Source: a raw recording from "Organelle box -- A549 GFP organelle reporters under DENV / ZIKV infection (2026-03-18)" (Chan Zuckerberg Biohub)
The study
Live A549 human lung adenocarcinoma cells, each well carrying one GFP-tagged organelle marker, were imaged every 6 h on a spinning-disk confocal in two uninfected wells, one dengue-virus well and one Zika-virus well. The collection records organelles and label-free cell structure during infection.

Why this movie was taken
It is one of 9 fields from the Zika well (D1) with this marker; 9 dengue fields (C1) and 18 uninfected fields (A1, B1) share layout and contrast. Nobody chose it for what it shows. Left: GFP-tagged MAP4, a microtubule marker, as a maximum projection that may not span the whole cell depth (gamma 0.7; brightest parts can saturate). Right: label-free phase of the same field, one plane, reconstructed from brightfield. 0.353 µm per pixel; the fluorescence is reduced in size. Four frames, at 0, 6, 12 and 18 h after the first; filming began a few hours after virus was added, exact delay and dose not given. No channel reports which cells are infected. Cells can move, divide or detach unseen between frames. Bleaching, drift and focus are uncorrected.

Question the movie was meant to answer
In a Zika-exposed well, do the MAP4 pattern, cell shape or cell number change over 18 h, and if so, how and in which cells?

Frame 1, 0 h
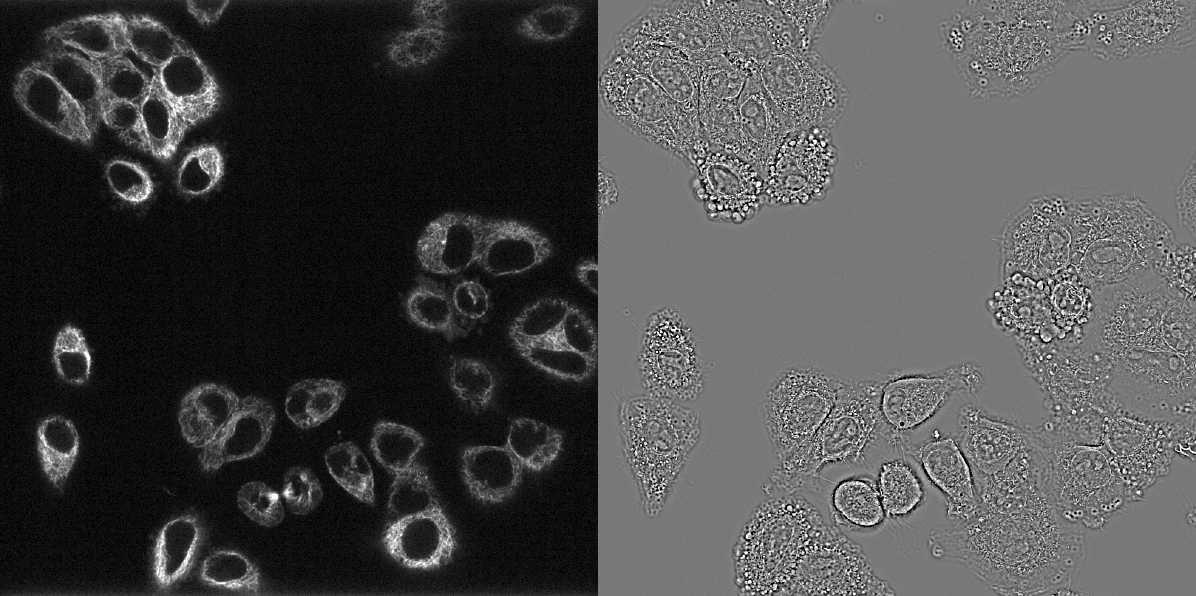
These A549 lung epithelial cells carry GFP-MAP4, which binds along microtubules and helps stabilise them, so the signal reports the tracks that position organelles, carry vesicles and build the spindle. The experiment asks whether this array changes in a Zika-exposed well. In other cell lines, Zika gathers microtubules and intermediate filaments into a cage around ER-derived replication sites beside the nucleus, and later kills cells.

At this first time point most cells hold an interphase array, a fine mesh wrapped around a dark nucleus that excludes MAP4. Several cells concentrate the mesh on one side of the nucleus, which could simply be the normal centrosomal array. Phase shows many cells spreading well beyond their MAP4 signal, probably because the projection misses the thin basal edge.

The population is still dividing: two small, rounded sisters are finishing cytokinesis, with MAP4 brightest where they meet, as expected for bundled microtubules in the intercellular bridge. Two pairs of cells, one below the large epithelial island and one in the right-hand group, are compact and covered in bleb-like vesicles, and in the latter one nucleus is crossed by a MAP4 streak, probably microtubules in a nuclear fold. These cells look stressed, but nothing here shows whether virus is the cause.

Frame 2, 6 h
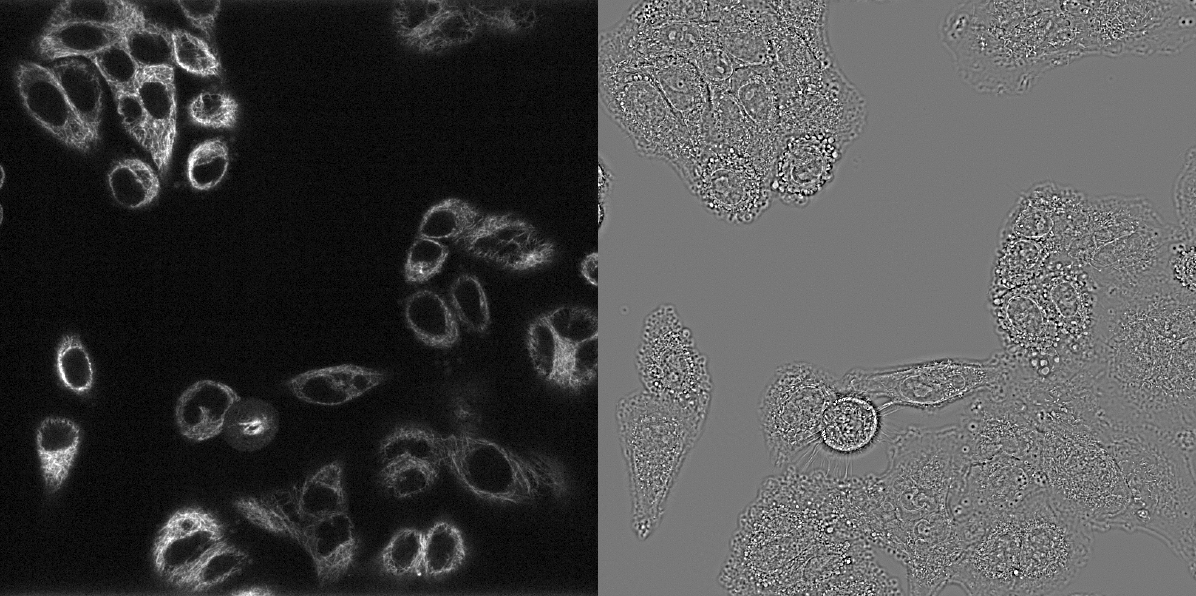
The population keeps cycling, with no sign yet of virus-induced arrest or cell loss. Near the earlier sisters, one of two touching cells has entered mitosis. It has rounded up on retraction fibres, dismantled its interphase mesh and gathered MAP4 onto a compact spindle, leaving a faint diffuse pool. Three other cells have probably divided unseen, because two smaller cells now sit where each one was: one in the right-hand group, one at the right border of the large island, and one bright cell near the bottom, whose successors share a MAP4-rich contact. The earlier sisters are no longer round and have probably respread among the cells below, some of which now show long, loosely splayed microtubules.

The blebbed pair in the right-hand group is respreading: the MAP4-free nuclear areas have roughly doubled and the MAP4 streak is gone, although vesicles still fringe both cells. They may have been daughters leaving division rather than stressed cells. Below the large island, one blebbed cell has flattened while its neighbour remains compact and vesicle-covered.

The mitotic cell's neighbour has a MAP4-filled notch in its nucleus. That could be an ordinary centrosomal array or an early cage, but uninfected A549 cells also carry such notches, so it is weak evidence for infection.

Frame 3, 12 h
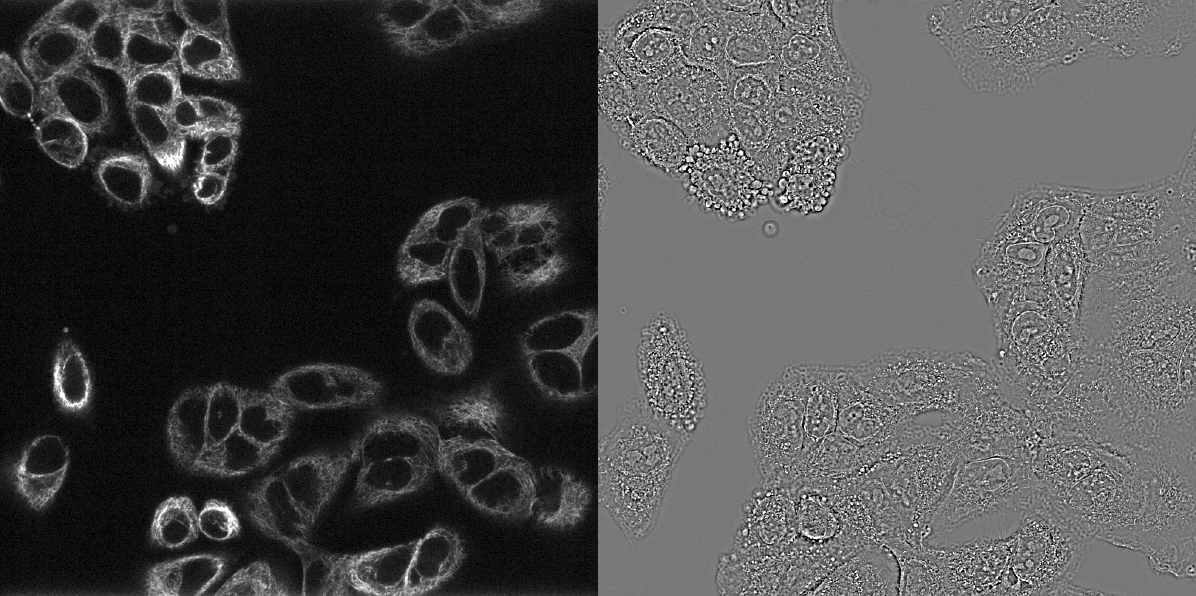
Cells still divide in this interval, but a few now carry unusually shaped microtubule arrays. The spindle-bearing cell has left mitosis: it and its neighbour are replaced by a flat cluster of four nuclei, each enclosed by interphase MAP4 mesh. Probably both cells divided, although a migrating cell could account for the fourth nucleus. One nucleus in the cluster is notched, which by itself does not mark a cage. In the right-hand group, two nuclei now share the place of one large cell, probably another division. At the left border of the large island, two smooth-edged cells are joined by a thin beaded MAP4 strand, perhaps a remnant of an intercellular bridge.

Two small, bright cells near the bottom could be fresh daughters or the two bright cells of 6 h drawing in. MAP4 curves inside their central voids as strands and loops, which an ordinary centrosomal mesh would not readily produce. In the separate two-cell group, one cell has narrowed and become more vesicle-covered, while its partner now draws a thin, sharp MAP4 arc along its nucleus.

Below the large island, the cell that had flattened is heavily vesiculated again. Its neighbour's position holds two small MAP4-walled voids beside very bright signal, which could mean division, nuclear lobing or an early vacuole. Infection, stress and incomplete respreading all remain possible.

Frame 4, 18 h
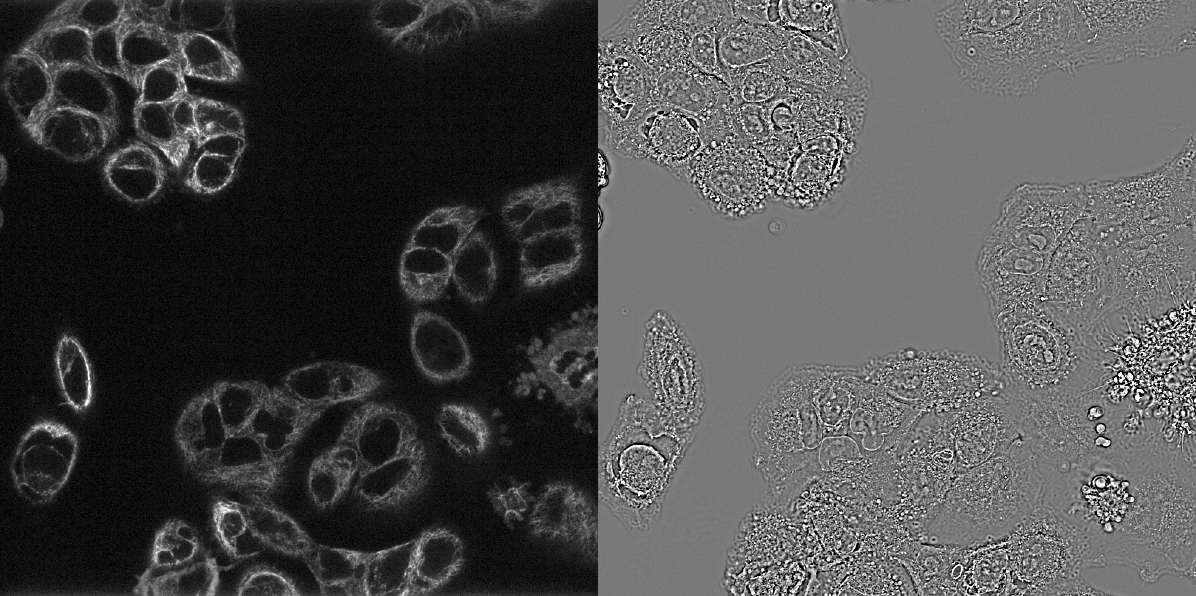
Microtubules and cytoplasm are now rearranged around the nucleus in many cells, not only in dying ones. In at least six cells, phase shows clear gaps or crescents around or beside the nucleus, with MAP4 pushed into a thin shell outside. The lower cell of the two-cell group shows it best: a gap about 5 µm wide separates an outer MAP4 ring from a faint inner shell around a sharply outlined disc, probably the nucleus, with a small MAP4 cluster over it. Others lie along the lower border of the large island and near the bottom, where MAP4 walls divide cells into several voids. The cells below the island have lost some surface vesicles, but one is now split into two MAP4-walled voids with phase-clear gaps, so it has not recovered.

These gaps look like vacuoles. Another field of this Zika well shows the same at 18 h; fields from both uninfected wells and one dengue field do not. In other cells, Zika swells the ER into vacuoles before a paraptosis-like death (PMC9555206), and in A549 it builds a microtubule cage around its replication sites and the nucleus (PMC13288479). Either could contribute; no marker here identifies the compartment.

At the right edge, the trio of large nuclei has become a thick, blebbed mass on retraction fibres, with diffuse MAP4 and bright strands between irregular voids: death or a multipolar mitosis. Nearby, the two-nucleus group is gone and a shrunken, blebbed cell with spiky MAP4 remnants sits in its place, probably dead. Many flat cells keep a normal mesh.

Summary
MAP4 binds along microtubules, so it reports the interphase mesh that positions organelles and the spindle that replaces it in mitosis. At 0 h most cells held a mesh around a MAP4-free nucleus, and two sisters were finishing cytokinesis. By 6 h those sisters had probably respread, one cell had rounded on retraction fibres with MAP4 on a compact spindle, and about three others had probably divided unseen. By 12 h the spindle-bearing cell and its neighbour had been replaced by a four-nucleus cluster with interphase mesh, while a few cells elsewhere showed MAP4 arcs and loops at or inside their central voids. At 18 h at least six cells had phase-clear gaps around or beside the nucleus, with microtubules squeezed into thin shells and walls; in one, a gap about 5 µm wide separated two nested MAP4 rings. These look like perinuclear vacuoles. In the same frame the trio of nuclei at the right edge had become a blebbed mass with disordered MAP4, either dying or in an abnormal mitosis, and a nearby two-nucleus group had been replaced by a shrunken, probably dead cell. Flat cells elsewhere kept a filamentous mesh.

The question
Yes for pattern and shape, in a subset of cells and mainly between 12 and 18 h. The change is a perinuclear one: clear gaps, nested MAP4 rings and void-dividing walls, in cells of the large island, the two-cell group and the bottom of the field. It recurs in a second Zika field and is absent at 18 h from one field of each uninfected well and from one dengue field. Texture contrast within cells in phase agrees: it ends higher in both Zika fields, while the uninfected fields end no higher than at 12 h. This links the change to the Zika well, but there is only one such well and no infection marker, so it does not prove which cells were infected. The pattern fits ER-derived vacuolation (PMC9555206) or remodelling with a microtubule cage (PMC13288479); surface vesicles and notched nuclei also occur in uninfected wells and are not diagnostic. Divisions continued to 12 h; two local collapses followed. Six-hour gaps, migration and field edges prevent a reliable net count.

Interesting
1. The perinuclear gaps may be swollen ER or nuclear-envelope space, or cytoplasm drawn away from a replication compartment. In the second Zika field some enclosed discs contain nucleoli, so at least some are nuclei ringed by vacuoles. I am confident of the change and moderately confident it is viral; test with ER-lumen, lamin and envelope-protein or double-stranded RNA labels, imaged every few minutes, in replicate wells.

2. The right-edge trio may have been one multinucleate cell: its three nuclei shared a central MAP4 mesh from 0 to 12 h, then one blebbed mass on retraction fibres took their place. Diffuse MAP4 with bright strands between dark lumps would suit a multipolar mitosis as well as death. Low to moderate confidence; test with membrane and DNA labels and a caspase reporter.

3. Cells below the large island carried heavy vesicles at 0 and 12 h and fewer at 6 and 18 h, yet by 18 h one had MAP4-walled voids with phase-clear gaps. Surface vesicles and perinuclear gaps may therefore be separate processes, the first common in uninfected A549 cells. Moderate confidence; test by tracking both features with a membrane dye and an infection reporter, with and without myosin inhibition.

